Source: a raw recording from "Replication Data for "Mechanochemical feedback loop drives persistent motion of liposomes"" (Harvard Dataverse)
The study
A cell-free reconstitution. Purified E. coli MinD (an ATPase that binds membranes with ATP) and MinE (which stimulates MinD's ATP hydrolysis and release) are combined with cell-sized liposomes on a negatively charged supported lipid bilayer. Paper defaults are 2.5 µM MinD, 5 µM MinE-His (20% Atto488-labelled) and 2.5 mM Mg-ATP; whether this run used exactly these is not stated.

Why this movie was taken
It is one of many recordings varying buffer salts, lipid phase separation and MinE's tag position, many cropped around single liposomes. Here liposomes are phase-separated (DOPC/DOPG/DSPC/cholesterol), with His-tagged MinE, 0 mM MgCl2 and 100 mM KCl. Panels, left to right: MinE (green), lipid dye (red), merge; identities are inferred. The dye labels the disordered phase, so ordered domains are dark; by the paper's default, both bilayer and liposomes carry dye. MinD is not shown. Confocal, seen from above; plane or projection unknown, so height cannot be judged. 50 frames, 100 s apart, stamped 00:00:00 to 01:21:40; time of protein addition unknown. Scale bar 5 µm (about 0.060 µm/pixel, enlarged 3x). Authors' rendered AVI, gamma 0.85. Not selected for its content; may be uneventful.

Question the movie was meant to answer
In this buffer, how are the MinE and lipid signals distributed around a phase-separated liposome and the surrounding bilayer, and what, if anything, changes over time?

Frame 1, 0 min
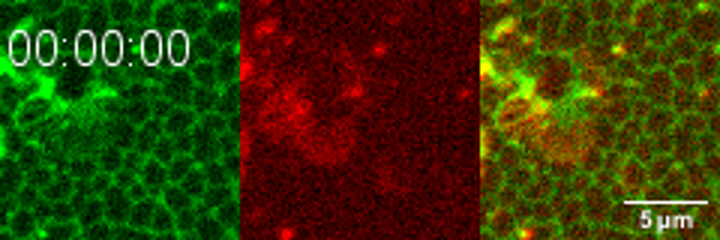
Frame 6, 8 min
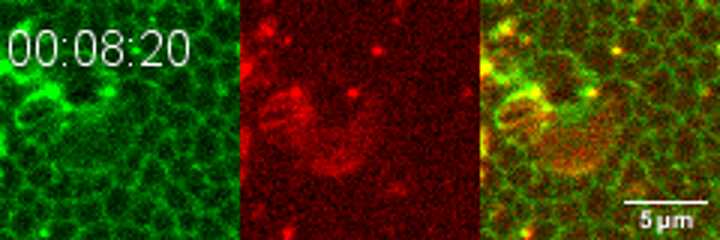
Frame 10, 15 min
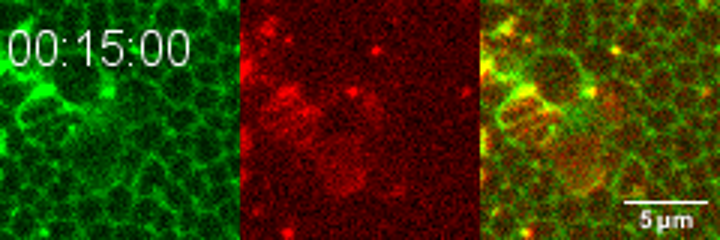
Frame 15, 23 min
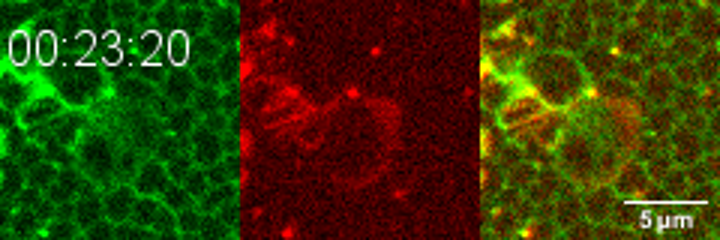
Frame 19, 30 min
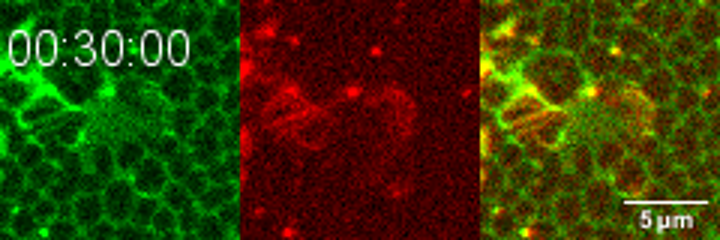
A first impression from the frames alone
The lipid passes through the same flank sequence twice, with handovers about 35 min apart, then reverses. Seen: between 0 and 33 min the dye moves from the flank opposite the fixed punctum, along the far flank, to the flank by the punctum. At about 35 min it fades there as a patch appears beside the oval. The same sequence fills 35-70 min and ends in a similar handover at about 70 min, before a reversal from about 75 min. The notes treated the first 30 min mainly as sliding, but it may be an earlier turn of the same cycle. Inference: a tilted or pinned vesicle could precess or roll with persistent handedness. Established: a passive liposome should wander without lasting direction, although two turns cannot exclude chance.

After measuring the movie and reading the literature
Lipid crescent circles one liposome about once
On one liposome sitting on a Min-protein-covered membrane, the bright lipid crescent went round the rim about 1.4 times in 48 minutes and then turned back, which is within what smooth random reorientation can do; an earlier turn could not be established.

Tests that could not be run come first: no no-ATP or no-MinE control, no membrane landmark and no 3D stack of this vesicle is available, so cause and mechanism are untested. Two tests that could be run went against the claim: the first of the two reported turns is not established, and the direction of the rest is not beyond chance.

A liposome with ordered and disordered domains sits beside bright debris on a bilayer covered by a fixed MinE mesh. The dye marks disordered membrane, seen as a crescent at the footprint edge. It is at the bottom for 20 min, then upper right, then top; at 33-35 min the bottom left lights up abruptly. The order recurs and the same handover comes at 70 min, 36.7 min later. One interval does not make a period.

I measured the angle of the edge signal in 13 analysis variants. From 23 to 72 min it advances by 453-515 degrees in 12 of 13, about 1.4 turns, including most variants that ignore the flank hidden by debris; one without background subtraction gives 98. It then goes back 46-79 degrees in 13 of 13. Before 23 min the vesicle slides about 2 um, and the change is positive in 8 of 13 and negative in 5. The dark sector crosses the visible lower right at both handovers. The crescent is not one travelling patch: in the second pass a patch fades in place while another arc grows.

Is this directed? Random walks as smooth as the data cover as much in the same window in 7-10% of runs, and in some window of that length in 21-30%; a rougher, worse-fitting walk does so in 1-2% and 5-8%. Sign-flips of the full trace gave lower values (0.0004-0.03), but that trace is fragile.

None of 5 other movies shows a repeated cycle. One side view from the same run tilts by about 90 degrees in two hours but cannot show circling. The Fig-5 vesicle translates for hours with a steady direction. One is too weakly asymmetric to measure, and two were judged by eye.

The simplest reading (inference) is slow reorientation of the vesicle or its domain, perhaps pinned by debris. Because a near-bilayer plane or a projection cuts a tilting cap, a small tilt could look like a large swing. Display and drift do not explain the handovers. Min-driven precession is left at about 10%.

The nearest opened papers are magnetically driven Janus vesicles and Min-driven spreading of flat vesicles. The source text was unavailable. What remains as new is one described vesicle.

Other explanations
1. Min-driven, persistently handed rolling or precession. For: 1.3-1.4 turns in one direction in 12 of 13 variants; AR1 P 0.01-0.02; independent or block sign-flips of the (fragile) full trace P 0.0004-0.03. Against: AR2/AR3 P up to 0.30, reversal, first turn of unclear sign, uneven speed, 0 of 5 other movies, Fig-5 vesicle translates without turning. No ATP control. About 10%.
2. Domain drifting or reshaping within a vesicle that does not turn. For: lower patch fades in place while another arc grows. Against: nothing decisive; no membrane landmark. The dark MinE hole fixed at (50,42), frames 27-50, is probably a cell of the static bilayer mesh. Included in the 70%.
3. Pinning by debris and punctum, giving stick-slip between preferred azimuths. For: plateaus near 50-60 and 430-440 deg (the same side, about 55-75 deg) with rapid handovers. Against: slow drift between. About 15%; compatible with the leading reading.
4. Focus, drift, rendering. A single plane or a projection of a tilting cap can turn a small tilt into a large swing of azimuth, so the size of the angle may be exaggerated; the handovers themselves are not rendering errors because mesh and static puncta stay put. About 5%.
5. Crescent follows MinE beneath it: red versus green at the same angle r = 0.04, inside the time-shift null -0.29 to 0.33. Not supported.

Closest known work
Nearest opened: PMC12931262 (passages read): phase-separated Janus vesicles and stick-slip vesicle motion driven by an internal magnetic particle; same kind of two-domain vesicle on a substrate, but externally driven and without Min proteins. 
PMC7986748 (passages read): MinDE oscillations deform and spread flat vesicles on a supported bilayer; same proteins, no two-domain vesicle orientation in the passages read. 
Source paper (not available, title and record only): same system, persistent translation. 
PMC6823393 (abstract in search only): Min proteins inside liposomes cause oscillatory deformation. 
Left as new: only a description of one vesicle whose domain azimuth circled about 1.4 times and reversed.

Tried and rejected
'Two turns' (+677 deg net): dropped, because the first 15 frames change sign with mask width, radial band and centre. Automatic circle fit: unreliable when only an arc shows; hand-set interpolated centres used, with a fixed-centre check. Dipole with left sectors simply deleted: net -22 deg, but deletion biases the mean vector; replaced by least-squares fitting of visible sectors, which restores +506 deg for frames 15-44. Independent sign-flip null rejected since steps are autocorrelated (lag-1 0.6). Phase in 3739-4: dipole too weak.

